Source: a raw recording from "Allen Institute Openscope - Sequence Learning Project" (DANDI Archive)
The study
Head-fixed mice on a running wheel passively watch three 2 s greyscale natural movie clips (A, B, C) while two-photon imaging records four visual cortical areas at two depths each. Random-order sessions come before and after training on the fixed sequence A-B-C, to ask whether cortical neurons come to predict a learned sequence and whether this is common to several areas.

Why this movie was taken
It is one unselected excerpt of many, from a random-order session with 2 earlier training sessions on record, 32 min in. Awake female mouse 677038 (106 days; Cux2-CreERT2;Camk2a-tTA;Ai93), V1, 263 µm deep; GCaMP6f in upper-layer excitatory neurons brightens when a cell fires. Left: fluorescence, fixed contrast. Right: dF/F against each pixel's median in this clip, 0% black to +28% white; flickering speckle is noise. 142 frames, about 0.42 s apart, each averaging 4 raw frames; motion-corrected, smoothed; 1.19 µm per pixel. Running speed 0 throughout. Onsets (s): B -1.2, C 0.8, C 2.8, grey 4.8, C 6.8, C 8.8, A 10.8, grey 12.8, grey 14.8, C 16.8, B 18.8, C 20.8, B 22.8, grey 24.8, A 26.8, B 28.8, C 30.9, grey 32.9, C 34.9, C 36.9, grey 38.9 to 46.9, A 46.9, A 48.9, grey 50.9, B 52.9, grey 54.9, grey 56.9, A 58.9.

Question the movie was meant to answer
Which cells, if any, change brightness, when, and does this relate to the clips or grey screen?

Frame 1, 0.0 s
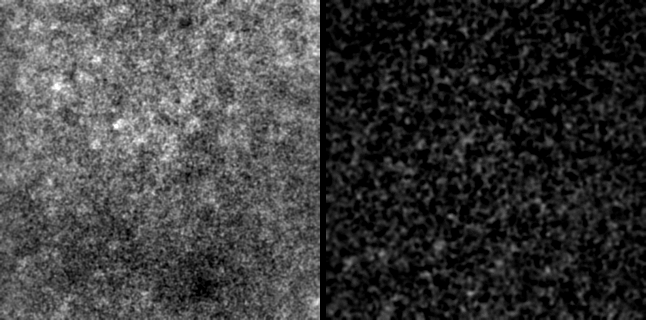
The tissue is mouse V1 at 263 µm, probably deep layer 2/3, where Cux2-lineage excitatory neurons carry GCaMP6f. These pyramidal cells receive visual drive relayed from thalamus through layer 4, along with local recurrent and feedback input, while inhibitory interneurons, unlabelled here, keep firing sparse. When a cell spikes, calcium enters through voltage-gated channels and binds GCaMP6f. In other work this sensor brightens within about a tenth of a second and fades over several tenths, so each 0.42 s frame can catch a burst but not separate spikes, and isolated spikes may be lost.

The experiment asks whether particular neurons fire to clips A, B or C, or to grey screen, in random order. The mouse has had two sequence-training sessions, so learned expectation could also shape responses, though one excerpt cannot separate that from tuning. The animal is stationary, so running-related gain is absent.

Clip B has been on for about 1.2 s, yet no soma is clearly active: dF/F is only weak speckle across the field. The few small bright spots in raw fluorescence lack matching dF/F peaks, so they more likely reflect steady resting signal than firing. Dim, uneven fluorescence means weak responses could be missed.

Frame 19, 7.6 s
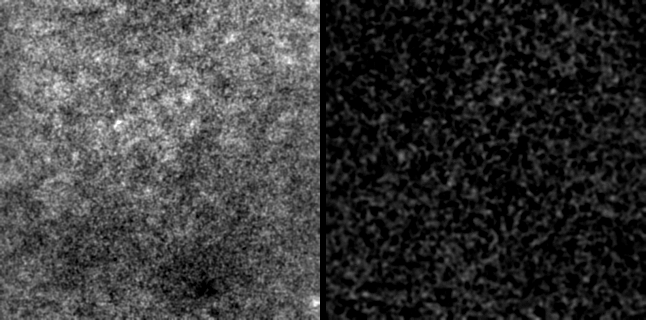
V1 neurons now fire sparsely, a few at a time and mostly briefly. Late in B (0.4 s), one soma near the centre-left and another at the upper side edge are intensely bright, then nearly gone 0.4 s later, so B was not without activity. During the back-to-back C clips, three cells brighten at the switch (2.9 s): one near an upper corner, one toward the top and one at the centre. The top cell had begun late in the first C (2.5 s) and fires again 1 s into the second (3.8 s). The central cell stays raised through most of the second C and peaks at 4.2 s, which suggests repeated bursts.

A soma near an upper corner is bright at 5.0 s, 0.2 s after grey onset, but it was already up at 4.2 s, so grey did not start it; firing that began in C is likelier than an offset response. Another, near the opposite corner, rises from 5.9 s and peaks at 6.3 s, 1.5 s into grey, which suggests spontaneous activity.

By 7.6 s, 0.8 s into another C, none of these cells stands out. The central and top cells have not clearly repeated in this C so far, so tuning to C remains unproven.

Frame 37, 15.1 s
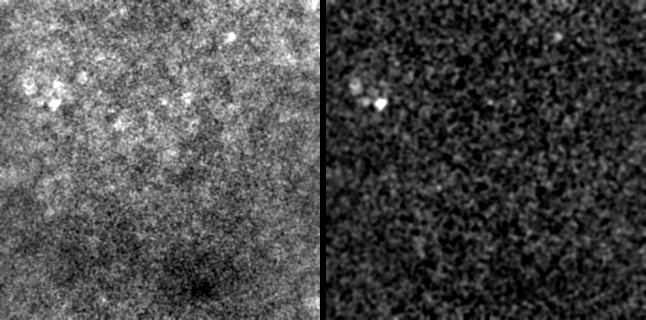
V1 stays quiet through most of the repeated C clips, then small groups of neurons fire around A and again during grey. Only a cell cut by a lower corner of the field brightens in the first C (8.0 to 8.4 s). No soma stands out at 8.8 or 10.1 s, so the cells active during C earlier again fail to repeat clearly.

Two somata near one edge fire early in A: the lower is already bright 0.1 s in (10.9 s), the upper joins at 11.3 s, half a second in, and both fade by 12.6 s. The upper cell's timing fits an early response to A, pending a repeat. The lower one may have started too soon to credit A.

A soma low in the field then fires strongly at 13.0 s, 0.2 s after grey begins, and stays bright at 13.4 s, so it is either a late-A or offset response or ongoing activity. At 13.9 to 14.3 s, a cell beside the lower of the A pair, probably a separate neighbour, takes over. A cluster builds from 14.3 s, and at 15.1 s about three neighbours are bright, one ring-shaped because GCaMP6f is largely excluded from the nucleus. The screen has been grey for 2.3 s, so shared or recurrent input is likely. Background fluorescence also rises field-wide without any displacement of the tissue, probably from neuropil activity.

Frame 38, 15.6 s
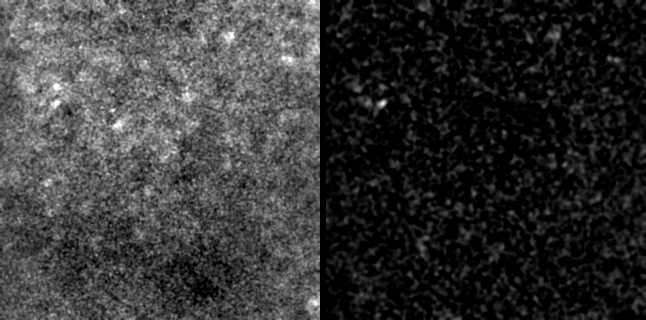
The neuron cluster that lit up during grey is already fading, and no new cell clearly joins it. After 0.42 s the brightest soma has lost roughly half its signal; its ring-shaped neighbour has sunk almost to speckle, and a faint signal remains between them. The bursts have probably ended, with pumps and exchangers clearing calcium as GCaMP6f releases it; a loss of this size in one frame needs no other cause. The screen has stayed grey for 2.8 s, so no clip change explains the rise or fall, which still favours ongoing activity.

Background dF/F also drops across the whole field. The tissue pattern stays in register to well under a micrometre and looks no less sharp, so a fall in shared neuropil activity is likelier than axial movement. The co-firing at 15.1 s therefore stands as real, though the weaker cells are still close to the noise.

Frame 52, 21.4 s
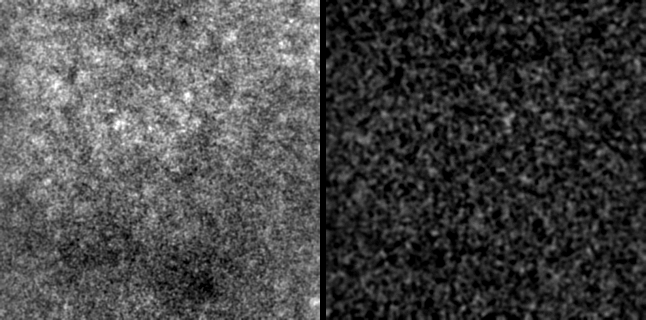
V1 produces its broadest synchronous event so far just as C replaces grey. At 16.4 s, still grey, two sources glow near the fading cluster. At 16.8 s at least seven separate, soma-sized cells, scattered over much of one half of the field, are bright in a single frame, and by 17.2 s only traces remain. The frame straddles or just follows the clip change, so a fast onset response is possible, but earlier C onsets did not recruit this group; a shared ongoing volley is at least as likely.

At 17.7 s, 0.9 s into C, one soma toward an upper side fires clearly and a few others brighten weakly. One of these, toward the top, is the cell that fired 1.0 s into C at 3.8 s, so it has now been active at a similar phase in two of five C clips, a weak hint of tuning.

The spot left of centre, which I had read as steady resting signal, brightens by 18.5 s, late in C, becomes intensely bright at 18.9 s, 0.1 s into B, and fades through 19.3 s. This is a real burst, because it peaks while background is at its lowest, and it began before B. Two somata low in the field glow 1.4 s into B (20.2 s). At 21.4 s, 0.6 s into C, no soma is convincingly active.

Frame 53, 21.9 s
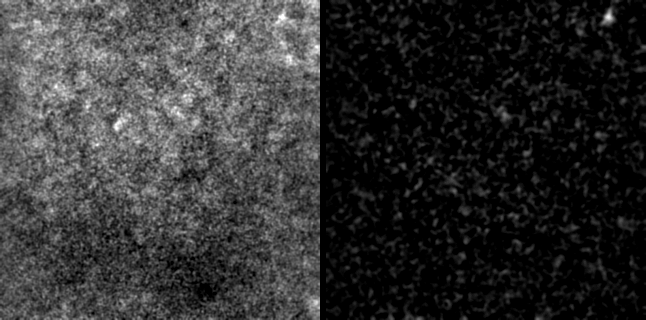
One V1 neuron near an upper corner probably fires a burst about 1.1 s into this C clip. Its soma-sized signal goes from indistinguishable at 21.4 s to the strongest in the field one frame later, and the same spot brightens in raw fluorescence. Such a fast, local rise fits calcium entering with several closely spaced spikes. It is a different neuron from the upper-corner cell of 5.0 s, which lies at the opposite corner, so this is not a repeat.

Background dF/F meanwhile falls across the field while the tissue stays in place. It rose about half a second into this C and in most earlier C clips and fell again after about 1 s, so the neuropil is probably following the clip. A faint patch near the centre persists through both frames, perhaps weak activity, but too close to the speckle to count as a response.

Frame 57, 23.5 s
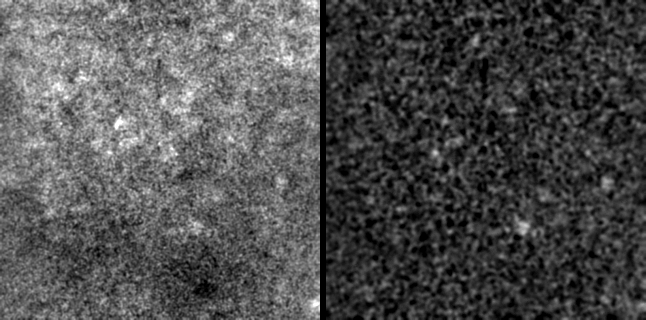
V1 neurons fire in quick succession across the switch from C to B, each standing out for only a frame or two. The corner cell is nearly back to speckle by 22.3 s. At 22.7 s, just before B begins, a soma above the centre brightens, with faint extensions that may be its dendrites. A weaker source below it lies at the site of the central cell that fired through the C clip of 2.8 to 4.8 s. B therefore did not start this firing.

By 23.1 s, 0.3 s into B, that soma has faded to a trace and a separate cell toward an upper corner is the strongest in the field. Its timing suits an early response to B, but one trial cannot establish tuning. It is gone by 23.5 s, when two or three other cells brighten weakly; GCaMP6f can decay this fast after a short burst.

Background dF/F sinks field-wide late in C and climbs by about 4% by 0.7 s into B. The tissue does not move, and in two other recordings of this mouse B lifts the background in the same way, so this is probably a visually driven neuropil response. In other V1 imaging, neuropil follows the stimulus more reliably than single somata do (PMC5519560).

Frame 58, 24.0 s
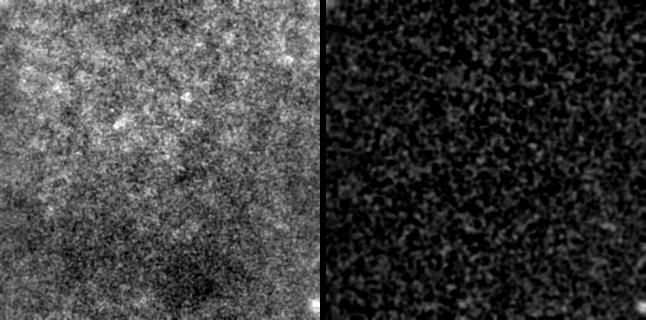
One neuron cut by a lower corner of the field probably fires about 1.2 s into B, while the rest of V1's imaged population falls back to speckle. Its soma goes from slightly raised at 23.5 s to the only clear dF/F source, and it also brightens in raw fluorescence. It rises while the background drops and the tissue stays in place, so a local calcium influx is likely. The same corner cell was active during a C clip at 8.0 to 8.4 s, so it is not selective for B.

The weak cells of 23.5 s are gone within one frame, as expected of GCaMP6f after brief bursts. Background dF/F falls everywhere from its early-B peak, probably because the shared neuropil response is passing. The spot left of centre stays bright in raw fluorescence with no dF/F peak, consistent with resting signal here.

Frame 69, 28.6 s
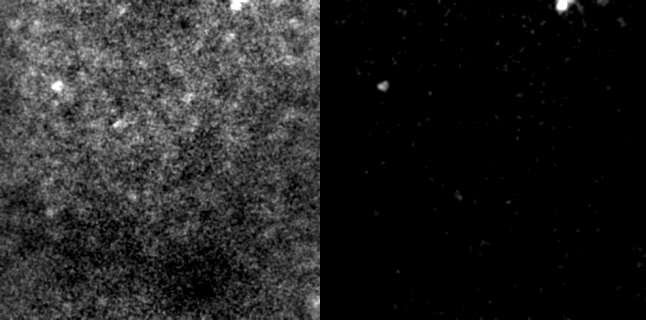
V1 neurons fire in two brief groups, one as B ends and one late in A, with little activity between. The lower-corner cell is brighter still at 24.8 s, so it was firing during B. Three other somata, two near opposite upper sides and one near the centre, join it at that moment. A source at the upper side edge also glows, at the site that fired late in B at 0.4 s. The screen turns grey only then, and V1 needs tens of milliseconds to respond, so late-B drive or ongoing activity is likelier than a grey response. All are nearly lost by 25.6 s.

No strong soma stands out 0.1 or 0.5 s into A, so the early-A pair from 11.3 s is not seen again. At 28.2 s, 1.4 s into A, an upper-side cell is intensely bright; it is the same cell that glowed at the start of the grey cluster at 14.3 s. By 28.6 s it is fading while a soma at the top edge saturates. Background is at its lowest here, as it was late in the previous A, so these are local calcium influxes on a quiet neuropil.

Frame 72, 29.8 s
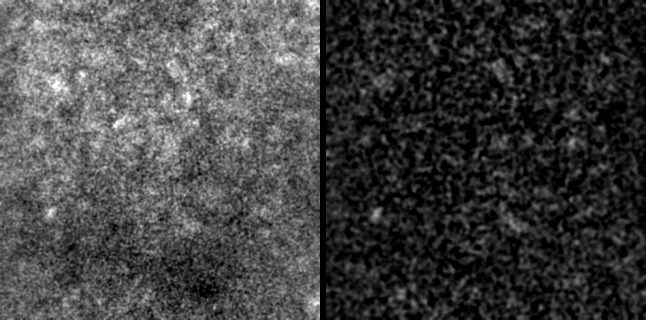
The late-A firing dies away as B begins, and B recruits no strong somatic response in its first second, although the neuropil responds strongly. At 29.0 s, 0.2 s into B, the top-edge soma is weaker and the upper-side cell is only a trace; both sink toward the speckle by 29.4 s, as expected of calcium clearance and GCaMP6f unbinding. Two other cells glow weakly at 29.0 s only, too briefly to call B responses.

Background climbs field-wide to about 6% above its usual level at 0.6 s into B, then partly falls. The tissue neither shifts nor blurs, and the previous B produced a smaller rise at the same phase, so aggregate visual drive to axons and dendrites is the likeliest source.

The strong upper-corner signal seen 0.3 s into the previous B does not recur, weakening the case for its tuning. The lower-corner cell is also quiet at 1.0 s, slightly before its earlier response. One small source at lower left brightens faintly; it lies where a soma glowed 1.4 s into B at 20.2 s, so it may be a weak repeat.

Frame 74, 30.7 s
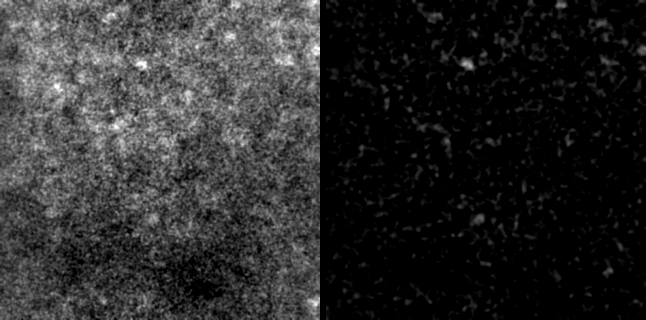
V1 again fires sparsely late in B, and one cell now repeats. At 30.3 s, 1.5 s into B, a source at the upper part of one side edge brightens sharply, then weakens by 30.7 s. It sits where a cell fired 1.6 s into B at 0.4 s and, more weakly, as B ended at 24.8 s, so late B has recruited this site in three of four B clips and no grey screen so far. This is the best candidate yet for tuning to a particular moment of a clip, though the cell is cut by the field edge.

A soma above the centre begins to rise faintly at 30.3 s and becomes the strongest source at 30.7 s, joined by a weaker one below the centre. Both rise while background dF/F collapses field-wide, so local calcium influx is likely. Both precede C, so C did not cause them. The background collapse comes at the same late phase as before in B, without tissue movement, and probably marks the end of the neuropil response.

No lower-corner soma stands out at 1.5 or 1.9 s, the late phase when one fired in the previous B, which weakens the case for its B tuning. The faint lower-left source of 29.8 s is gone one frame later.

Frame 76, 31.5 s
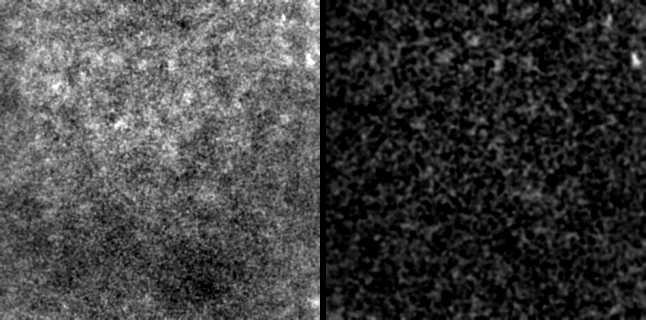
One V1 neuron near the upper side edge probably fires about 0.6 s into C, while the two cells active at the end of B have gone quiet. The somata above and below the centre are already nearly lost in the speckle at 31.1 s, 0.2 s into C, which fits brief late-B bursts followed by calcium clearance. Background dF/F rises field-wide in early C, as in most earlier C clips, which fits a neuropil response.

The edge source is absent in dF/F at 31.1 s and the brightest in the field at 31.5 s, and it is also bright in raw fluorescence. It lies about 16 µm from the late-B edge source of 30.3 s, while the tissue itself shifts by less than a micrometre, so it is a neighbouring cell rather than the same cell displaced. A weaker source nearby sits where the upper-corner cell fired in C at 21.9 s, a faint possible repeat. No soma stood out at this phase of C at 21.4 s, so tuning to C is unsupported.

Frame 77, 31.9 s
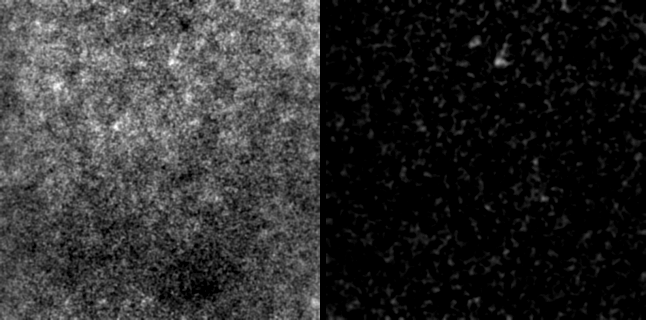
One V1 neuron above the centre probably fires about 1.0 s into C, just as the side-edge source disappears. Its soma was only a faint patch at 31.5 s and is now the strongest dF/F source, with a thin extension that may be a dendrite; a weaker neighbour also stands out. Both rise above the speckle while background dF/F falls field-wide, so local calcium influx is likely. The background drop comes about 1 s into C as in earlier C clips and probably reflects the neuropil response passing.

The edge source goes from bright to speckle in one frame. Other brief events in this movie fade at a similar rate and the tissue has not moved, so a short burst followed by GCaMP6f decay is enough to explain it.

A cell toward the top also brightened about 1 s into C at 3.8 and 17.7 s, but it lies some 30 µm from this one. The soma that fired late in B at 30.7 s is about 40 µm away. So this is a new cell rather than a repeat, and selectivity for C remains unproven.

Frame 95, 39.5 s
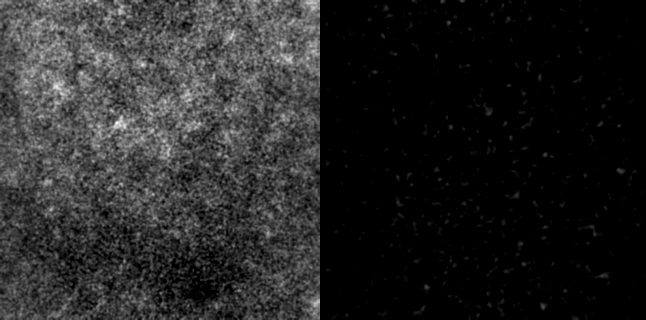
V1 neurons keep firing to the end of one C, fall quiet in grey, then fire in small groups during the next two C clips. At 32.4 s, 1.5 s into C, a cell toward an upper side brightens with several weaker ones, and at 32.8 s two others, one near the top and one toward a side, are bright. The top one had also glowed 1.3 s into C at 18.1 s. All are gone by 33.2 s, 0.3 s into grey.

By 35.7 s, 0.8 s into C, two compact somata toward one side are intensely bright in both dF/F and raw fluorescence, with a few weaker sources. Both are mostly gone by 36.6 s. One of the pair is at the site of the ring-shaped cell that fired in grey at 15.1 s, so it is not selective for C; the other had at most a trace 0.8 s into C at 7.6 s. Background rises field-wide at the same early-C phase as before, probably from neuropil.

At 38.2 s, 1.3 s into the second C, one cell near an upper corner and another below the centre brighten modestly. At 38.7 s the top cell brightens again, so it has been active in the second half of three C clips, a weak candidate for a C response. A low source glows at 39.1 s, 0.2 s into grey, but by 39.5 s none stands out.

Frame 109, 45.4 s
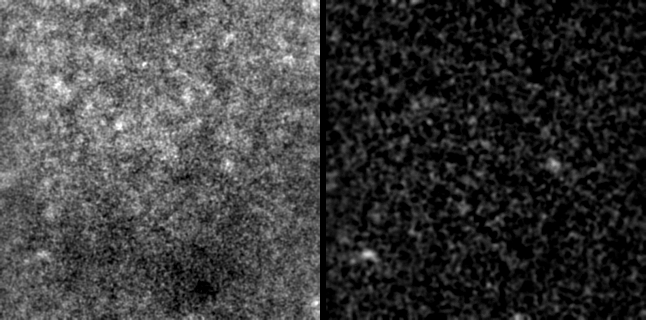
V1 stays almost silent for the first several seconds of this long grey period, then a few neurons become active without any clip to drive them. From 39.5 to 43.3 s no soma stands out strongly; a weak central patch at 41.6 s barely exceeds the speckle. With the clips gone, feedforward drive is probably low and inhibition keeps most pyramidal cells below threshold.

At 44.6 s, 5.7 s into grey, a cell near the upper side brightens modestly, with a brighter source cut by an upper corner; both have dimmed by 45.0 s. At 45.4 s two other somata stand out, a stronger one at lower left and a weaker one right of centre, both also visible in raw fluorescence. So late after the last clip, small bursts from ongoing recurrent or state-related input are likelier than an offset response.

Background dF/F is low early and rises field-wide from 44.6 s. The tissue stays in register and equally sharp, so increased neuropil activity is the likelier cause, and with no clip it must be internally generated.

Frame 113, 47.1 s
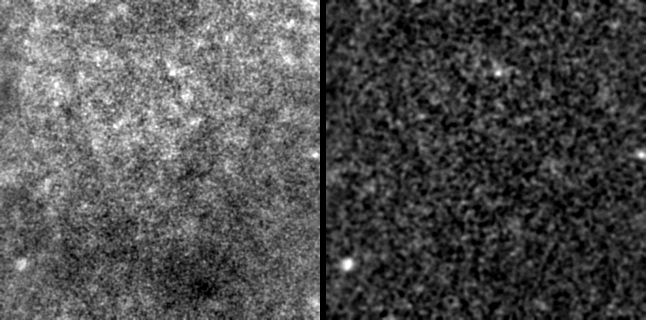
One V1 neuron right of centre probably fires a strong burst 6.9 s into grey, the clearest case yet of activity without a clip. Its soma rises from the weak signal at 45.4 s to saturate dF/F at 45.8 s, is dimmer but still bright at 46.2 s, and is only a trace by 46.7 s. This fits calcium influx, then clearance and GCaMP6f unbinding. Because the soma and the surrounding tissue stay put, movement is unlikely; recurrent or state-related input is the likelier driver.

By 46.7 s, just before A, a soma near an upper corner and a weaker one above the centre brighten, so A did not start them. At 47.1 s, 0.2 s into A, the corner cell is gone, while a lower-left soma, offset from the 45.4 s one, and a side-edge source are bright. An early A response is possible but unproven. Background has been climbing since before A and peaks just after A begins. Part of this is therefore ongoing neuropil activity, perhaps topped up by the early rise that earlier A clips also showed.

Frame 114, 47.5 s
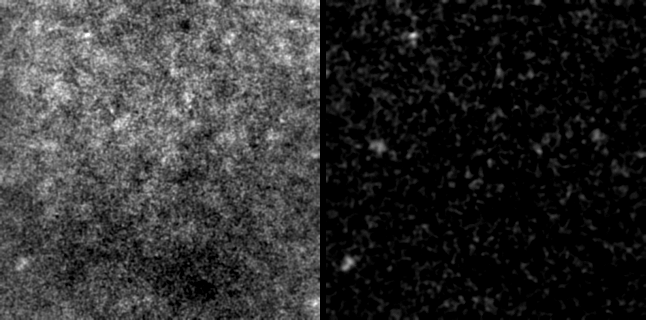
The lower-left V1 neuron is probably past the peak of its burst 0.6 s into A, while a few other cells begin to brighten weakly. Its soma dims over one frame but stays in place in both raw fluorescence and dF/F, even though background drops sharply across the field. That fits calcium being cleared after real firing. The side-edge source and the one above the centre fall to traces, as GCaMP6f decay allows; the background fall matches earlier A clips, where it also declined after the first half second.

A compact source near the top, absent at 47.1 s, now stands out and is visible in raw fluorescence, so a small burst is likely. A broader patch toward the left side lies on the upper soma of the early-A pair, which fired at 11.3 s, also 0.5 to 0.6 s into A. This cell has therefore been active at the same moment in two of three A clips, being quiet in the A at 26.8 s, and its partner does not join it now. It is a modest candidate for an A response. A fainter patch toward the right is less certain.

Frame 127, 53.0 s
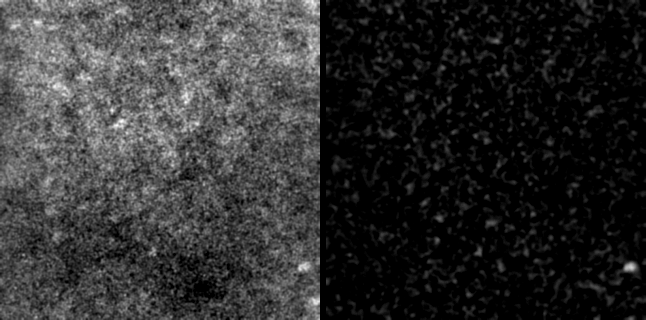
Several V1 neurons fire together late in the first A, and some return as the second A ends; single cells then take over during grey. At 48.3 s, 1.4 s into A, four separate somata stand out: two near an upper corner, one on the same side and one near the bottom. All are also bright in raw fluorescence, which favours calcium bursts. Background is higher in the upper part of the field without any distortion of the tissue, so neuropil there may be driven more, perhaps because it views a different part of the scene. Another side cell brightens at 48.8 s.

A cell near the top brightens 1.1 s into the second A. At 50.4 s, 1.5 s in, the four are quiet and background is very low, as late in earlier A clips. But at 50.9 s, as this A ends, the bottom soma and one upper-corner soma brighten again, with a side-edge cell. So late A has recruited two of the four twice, somewhat later the second time.

In grey, an upper-side cell glows, peaking at 51.7 s, and a lower-left soma fires strongly 1.2 s in. By 53.0 s the latter is gone and a lower-corner cell is bright, only 0.1 s into B, probably too early to credit B.

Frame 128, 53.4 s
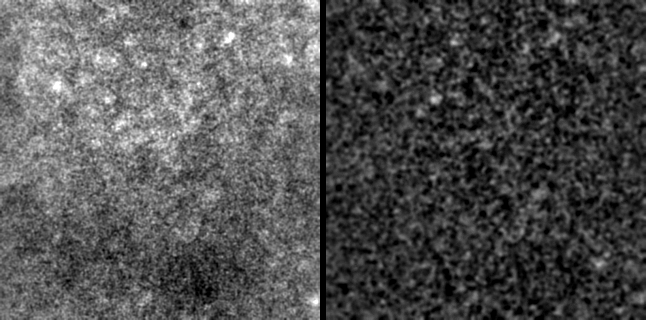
V1's imaged somata show no strong response half a second into B, but the neuropil does, and the lower-corner cell has already faded. Its soma was the clearest source at 53.0 s and is nearly lost one frame later, although background dF/F rises field-wide by nearly 6%. GCaMP6f decay after a short burst can explain this. The tissue has not shifted or lost sharpness, and the background rose by 4 to 6% at this phase of the two preceding B clips, so the rise is probably visually driven neuropil rather than a change of focus.

One small source above and left of centre brightens modestly in both views, with a weaker neighbour, so slight firing is possible. Another weak source near the lower corner is offset from the faded soma. The strong upper-corner signal seen early in B at 23.1 s is again not evident, further weakening the case for its B tuning.

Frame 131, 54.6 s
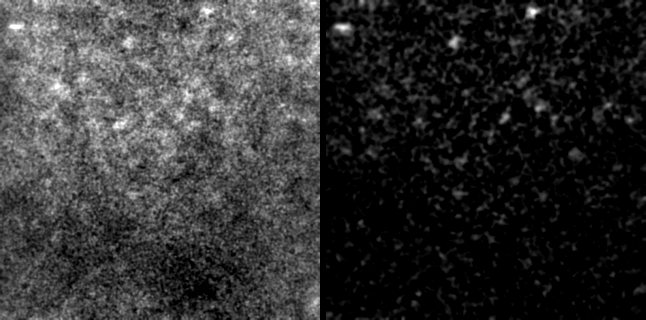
Several V1 neurons probably fire in turn through the second half of B, and two of them stay active long enough to look like more than a single-frame flicker. At 53.8 s, 0.9 s into B, a cell toward the upper left and another at the top edge brighten. The first is not the steady spot but the upper-side cell that fired late in A at 28.2 s, so it is not selective for either clip. By 54.2 s a source near an upper corner, a soma in the upper field and another near the centre stand out. The central one is only a trace by 54.6 s, but the corner and upper-field sources persist while background falls. That favours sustained calcium influx. The upper-field soma had fired mostly in C before, so it too responds outside one clip.

Background stays high in the upper field while the lower field sinks, as it did at the end of B at 24.8 s, which fits locally different neuropil drive. The top-edge cell dims and re-brightens while the tissue around it stays in place, so two bursts are possible. The late-B cell at the side edge, seen at 0.4, 24.8 and 30.3 s, is not clearly active here, and neither is the lower-corner soma, so B recruits these cells unreliably at best.

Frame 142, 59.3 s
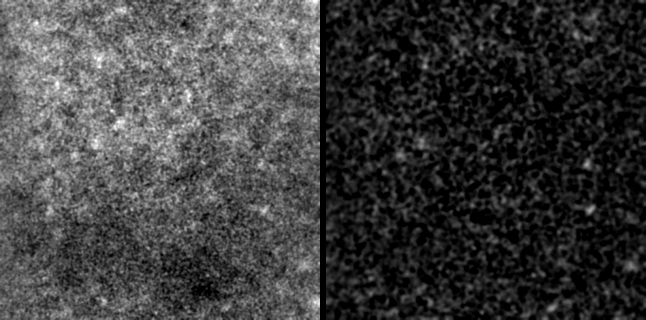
V1 falls quiet after B, then two neurons fire together 2.3 s into grey, with no clip driving them. A side-edge cell is bright at 55.1 s, 0.2 s into grey, possibly a late-B or offset response. By 0.6 s into grey all cells are lost. At 57.2 s, one compact soma below the centre and a weaker one farther to the side brighten strongly in both views, on a low background, so calcium bursts from shared or recurrent input are likely. By 57.6 s only a faint patch remains at the stronger soma, which calcium clearance explains, since the tissue has not moved.

By 59.3 s, 0.4 s into A, background rises field-wide, as it began to just before A. Only weak sources appear. Two toward one side, and one near the lower corner, were already up at 58.8 s, so A did not start them, and they lie on the opposite side from the early-A pair of 11.3 s, which stays quiet. A faint source left of centre sits near the cell that fired late in B at 0.4 s, not at the steady spot. Firing during grey is thus clearer here than any somatic A response.

